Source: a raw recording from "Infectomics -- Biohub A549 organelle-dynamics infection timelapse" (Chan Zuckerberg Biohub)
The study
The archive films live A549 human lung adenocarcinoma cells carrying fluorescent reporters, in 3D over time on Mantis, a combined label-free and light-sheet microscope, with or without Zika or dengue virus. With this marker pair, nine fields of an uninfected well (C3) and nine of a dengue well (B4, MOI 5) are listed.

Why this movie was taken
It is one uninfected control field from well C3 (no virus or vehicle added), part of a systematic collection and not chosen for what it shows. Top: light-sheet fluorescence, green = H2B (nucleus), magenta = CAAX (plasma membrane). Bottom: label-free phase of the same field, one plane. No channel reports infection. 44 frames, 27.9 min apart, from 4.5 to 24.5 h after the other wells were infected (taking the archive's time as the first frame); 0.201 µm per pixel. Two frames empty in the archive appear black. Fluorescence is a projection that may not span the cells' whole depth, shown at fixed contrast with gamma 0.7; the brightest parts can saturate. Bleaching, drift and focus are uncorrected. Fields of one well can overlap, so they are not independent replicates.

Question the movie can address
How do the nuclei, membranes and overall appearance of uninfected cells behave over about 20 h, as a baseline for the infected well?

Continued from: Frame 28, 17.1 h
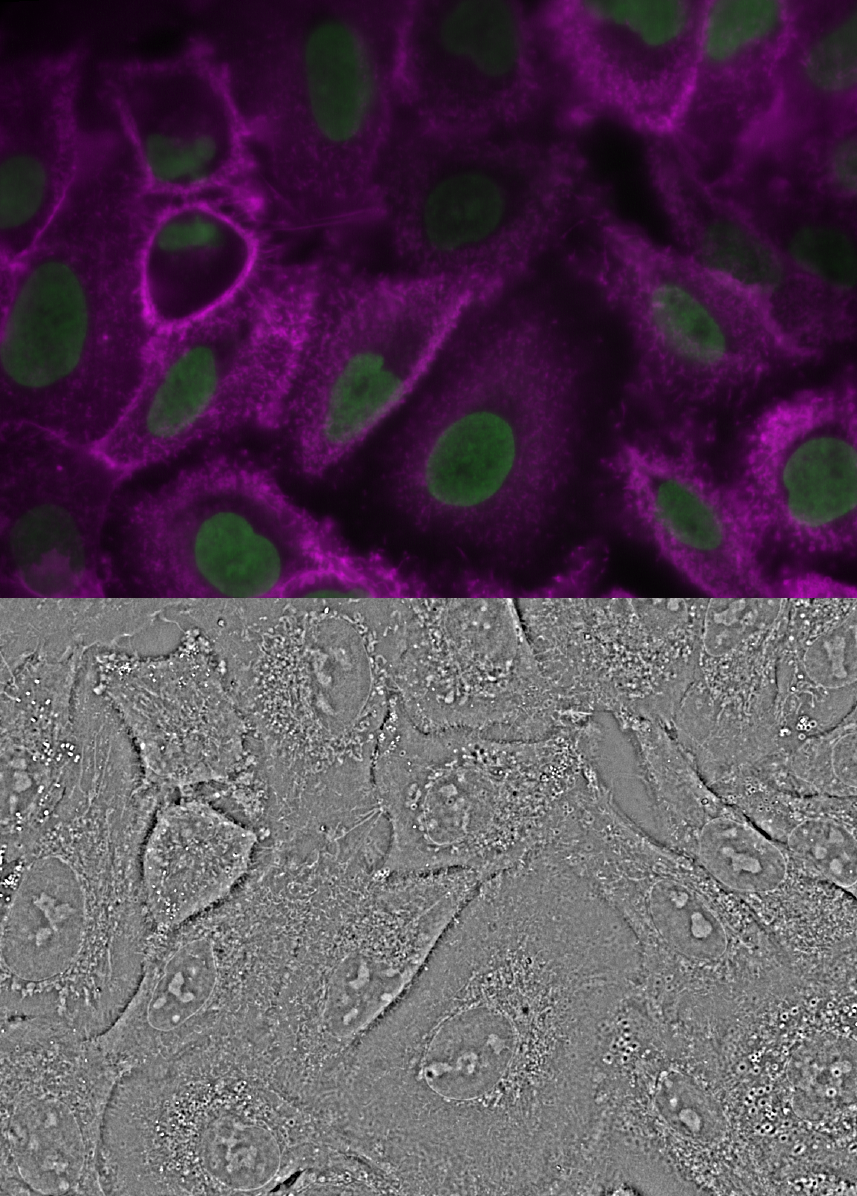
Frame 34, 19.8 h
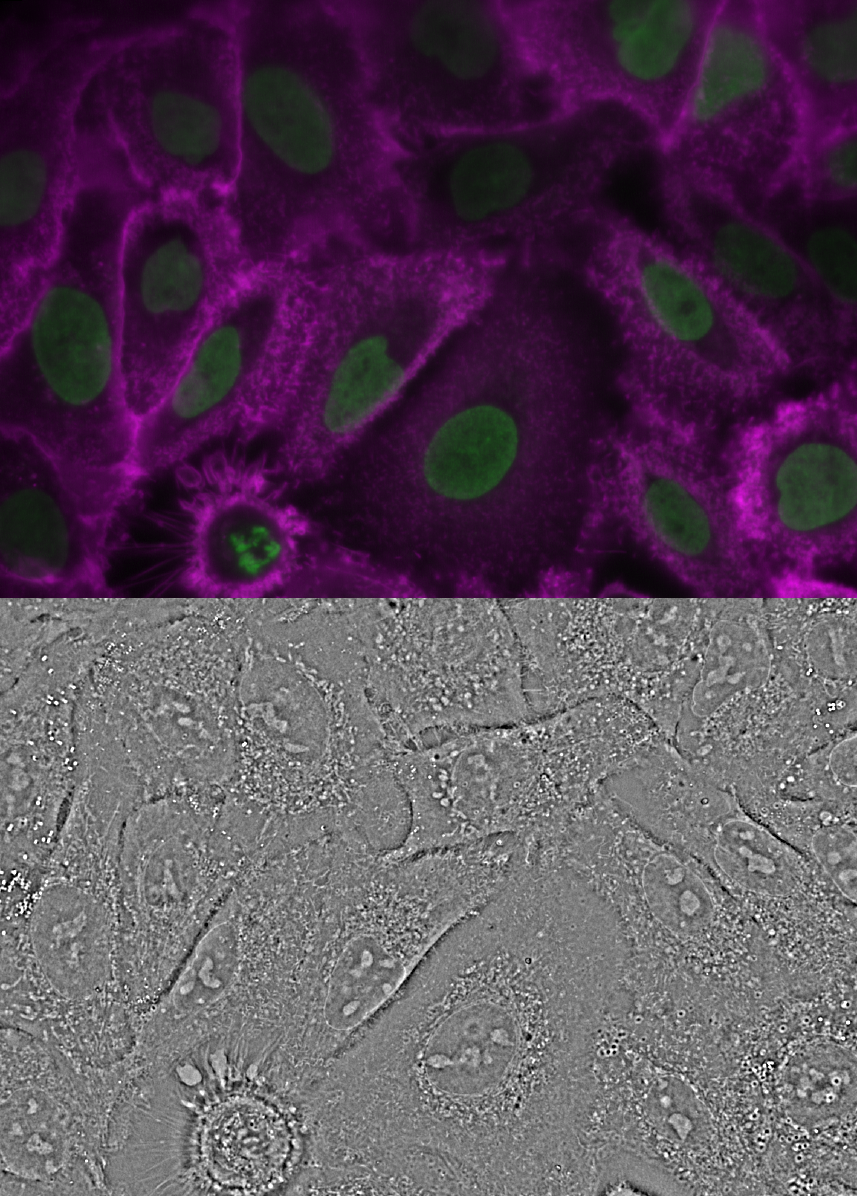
A fourth mitosis begins, but this one lingers before anaphase. The cell at the lower edge still has a decondensed, notched nucleus at 18.0 h. By 18.5 h its H2B is coarsely clumped into threads and its margins are pulling in, consistent with late prophase or early prometaphase. By 18.9 h it is a phase-bright sphere held by CAAX-positive retraction fibres. At 19.4 h most chromosomes gather in a crooked bar with one small mass lying apart from it, and at 19.8 h they form irregular clumps around a clear centre rather than a tight plate. Prometaphase with incomplete alignment is likely, although a tilted spindle could look similar. The spindle checkpoint may be delaying anaphase; light stress is another possible contributor. Rounded swellings at its edge may be blebs or swollen fibre ends. Mitotic timing therefore varies without infection: earlier divisions passed through rounding and cleavage faster.

The third mitosis succeeded. Its daughters flattened by 17.5 to 18.0 h, and their nuclei enlarged with nucleoli visible in phase. The lower daughter's nucleus then rounded and moved from beside its sister toward its own cell centre.

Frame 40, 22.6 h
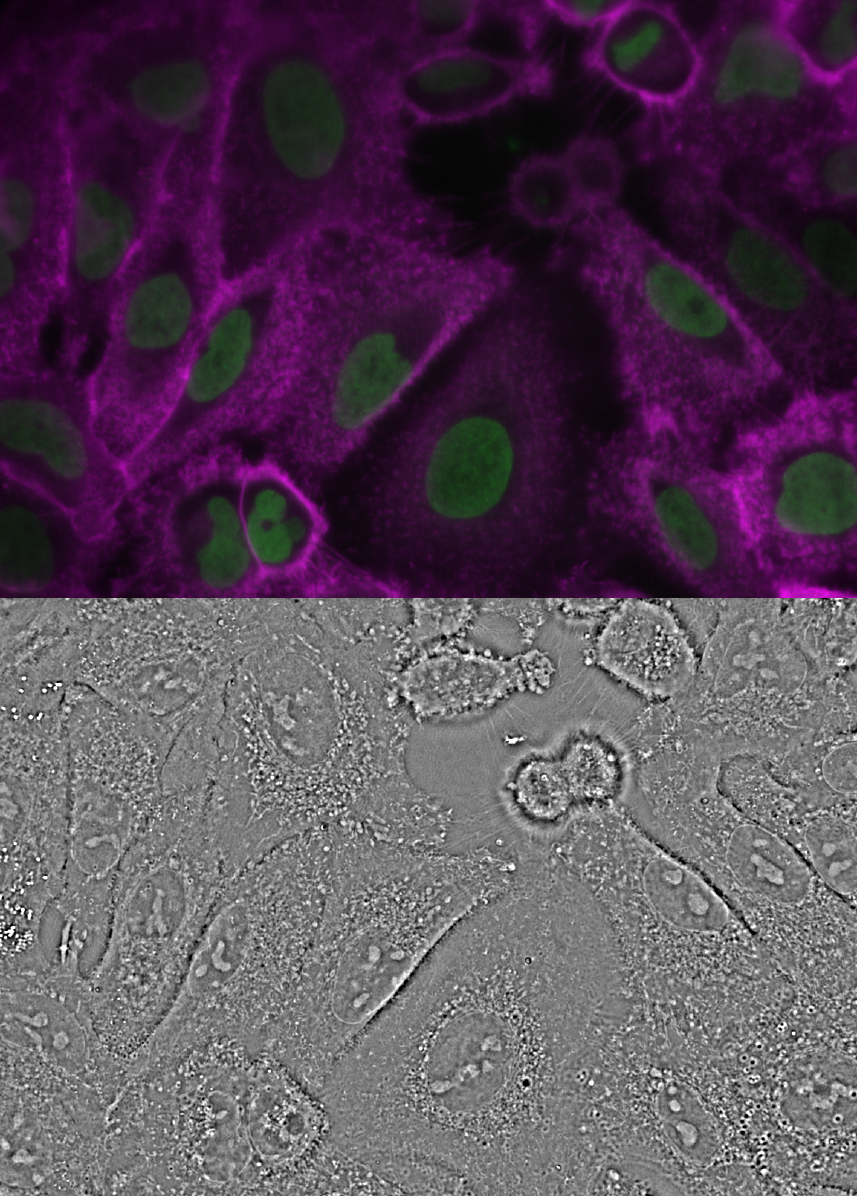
Division surges, with four more cells going through mitosis and one earlier mitosis ending abnormally. The lingering lower-edge cell cleaves by 20.3 h, only 28 min after its chromosomes looked unaligned. Both daughters keep multilobed H2B masses and are still compact at 22.6 h. In one, two lobes joined by a thin bridge enlarge and merge around a central hole, and a separate, dimmer round H2B body about 4 µm across sits beside them from 20.3 h, probably a micronucleus. Missegregated chromosomes that rebuilt their envelopes apart from the main mass probably explain this, as lagging chromosomes do in other cells (PMC7289584), so such nuclei arise without virus.

The large left cell is the contrast. Its chromatin is coarsely condensed at 20.3 h (prophase), its chromosomes have separated by 20.8 h, and its daughters are flattened and decondensing by 21.2 h.

Three upper neighbours then round up almost together. The first has cleaved by 22.2 h. The upper-right cell, whose interphase nucleus was lobed, has clumped chromosomes at 21.7 h, a plate-like mass at 22.2 h, and a compact H2B bar beside a probable sister at 22.6 h. The third rounds by 22.2 h and is a cleaving dumbbell by 22.6 h, its faint H2B probably out of depth. A further cell, cut by the upper-right corner, rounds at 22.2 h and holds a smaller nucleus at 22.6 h, so it has probably divided too. Their rounding strips the substrate between them, leaving retraction fibres. Why they coincide is unclear; similar cell-cycle timing or chance could suffice.

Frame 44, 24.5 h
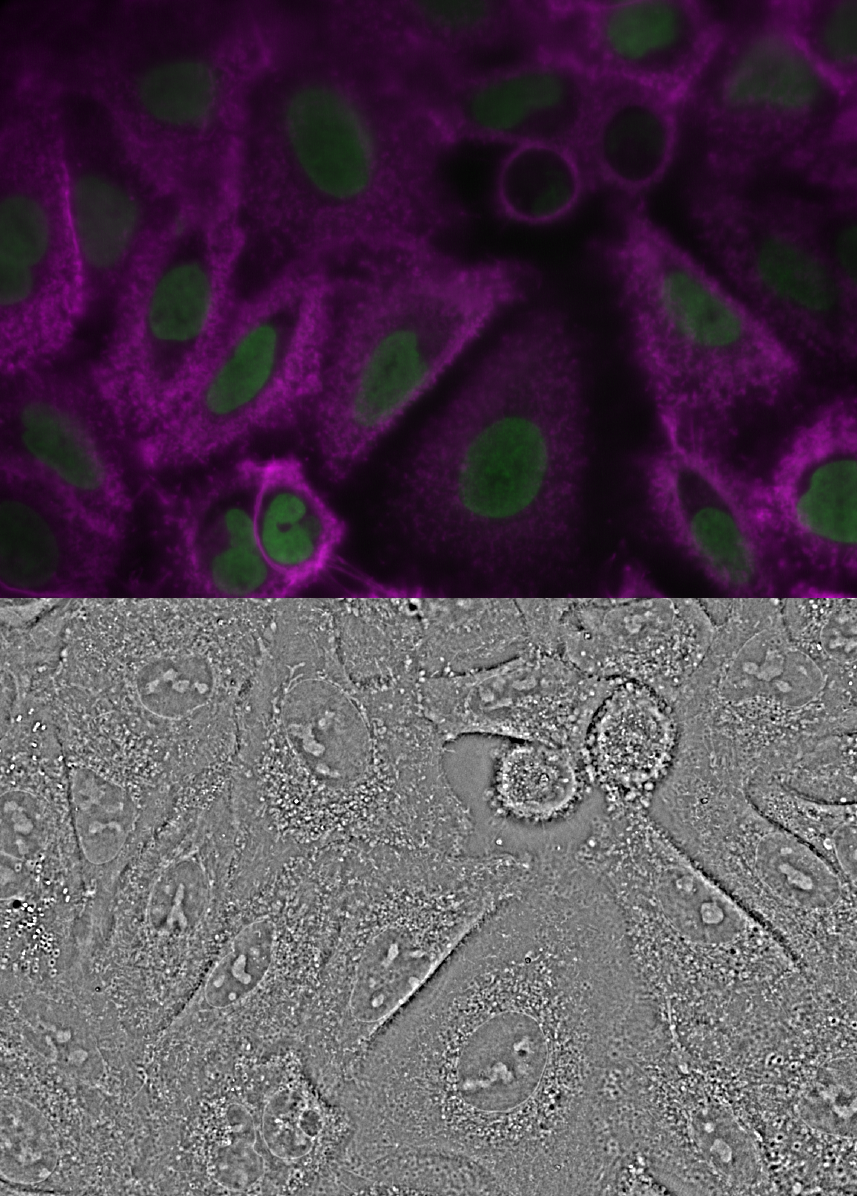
The system is moving from its burst of division into recovery, but not all daughters recover alike. The first upper daughter spreads into a triangle by 23.1 h and is flat, with nucleoli back in phase, by 24.5 h. Its upper-right neighbour's compact H2B bar enlarges into a decondensed interphase nucleus. This respreading re-covers much of the exposed substrate, leaving a small pocket.

The dumbbell's daughters separate by 23.1 h but remain phase-bright spheres through 24.5 h, the larger one with a knobbly, possibly blebbing edge. Others flattened within about an hour, so adhesion or mitotic exit is probably delayed. The smaller one's faint H2B changes from a narrow band to an off-centre mass, but depth hides its chromatin state. Neither visibly fragments.

The lower-edge daughters keep misshapen nuclei, one constricted into unequal lobes and the other curved around a central hole with its probable micronucleus still beside it, and they stay compact four hours after cleavage, so the defect persists. With eight clear mitoses, probably a ninth at the edge, and no overt death, this uninfected baseline already includes long-lasting rounding and abnormal nuclei.

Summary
These uninfected A549 cells kept a mostly continuous sheet by spreading, crawling, remaking contacts and dividing. From 4.5 to 11.5 h the clear substrate in view fell from about 8% to 2%, probably by actin-driven lamellipodia, although some contacts opened again. From 12.4 to 15.7 h the spindle-shaped cell migrated out between its neighbours, its tail releasing last, and adjacent cells partly covered the vacated ground.

Eight clear mitoses occurred: two by 7.8 h, a third at 16.6–17.1 h, a fourth at 18.5–20.3 h, and four more between 20.3 and 22.6 h. A ninth, cut by the field edge at 22.2–22.6 h, is probable. Cells rounded while retraction fibres marked their old footprint, condensed and separated their chromosomes, cleaved, and usually respread within about an hour. That cycle briefly exposes substrate, which daughters and neighbours re-cover. Two divisions departed from this pattern: the fourth left misshapen nuclei and a probable micronucleus, and one late pair stayed round to 24.5 h. No cell visibly died.

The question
The movie answers partly. Interphase nuclei stay decondensed with clear nucleoli, though several are notched (7.8, 11.5, 19.8 h) and one is multilobed (14.3 h). CAAX-positive margins ruffle and contacts turn over, while phase shows persistent granules and a continuous sheet. Rounding is mostly mitotic (6.4, 16.6, 19.8 h), but round daughters and abnormal nuclei also occur without virus (24.5 h), and another field of this well holds a cell that looks round from start to end, so neither alone would indicate dengue. H2B and CAAX dim together, most steeply before about 12 h, probably from bleaching or focus, so falling intensity is not a biological baseline here. Phase identified lamellae that CAAX missed. One field, with cells crossing its edges, cannot give population rates or show any difference from infected cells.

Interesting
The lower-edge mother had a chromosome mass apart from the rest at 19.4 h and scattered clumps at 19.8 h, cleaved by 20.3 h, and left a constricted nucleus in one daughter and, in the other, a nucleus curved around a hole beside a separate round H2B body of about 4 µm. Missegregation, or a chromosome ring enclosed before it compacted, could explain this; the separate body favours missegregation. I am fairly sure of the shapes, less of the cause. Faster 3D imaging with kinetochore and lamin markers, at several light doses, would test it.

The dumbbell's daughters stayed round for about two hours after cleavage. Delayed mitotic exit, weak adhesion or early death are possible. The rounding is clear, its cause is not. Full-depth H2B, a death dye and longer imaging would separate these.

The large central cell remained in interphase for 20 h while its granules gathered into a perinuclear ring: phase texture within 6 µm of the nucleus nearly doubled, mostly after 17 h, but rose much less 9–12 µm away. It could be a slow-cycling, polyploid or senescent cell, or simply between divisions; I am confident of the absence of division and fairly sure of the clustering, though a change in focus or thickness could add to it. A FUCCI reporter, DNA content, p21 staining and lysosome or lipid dyes would help.

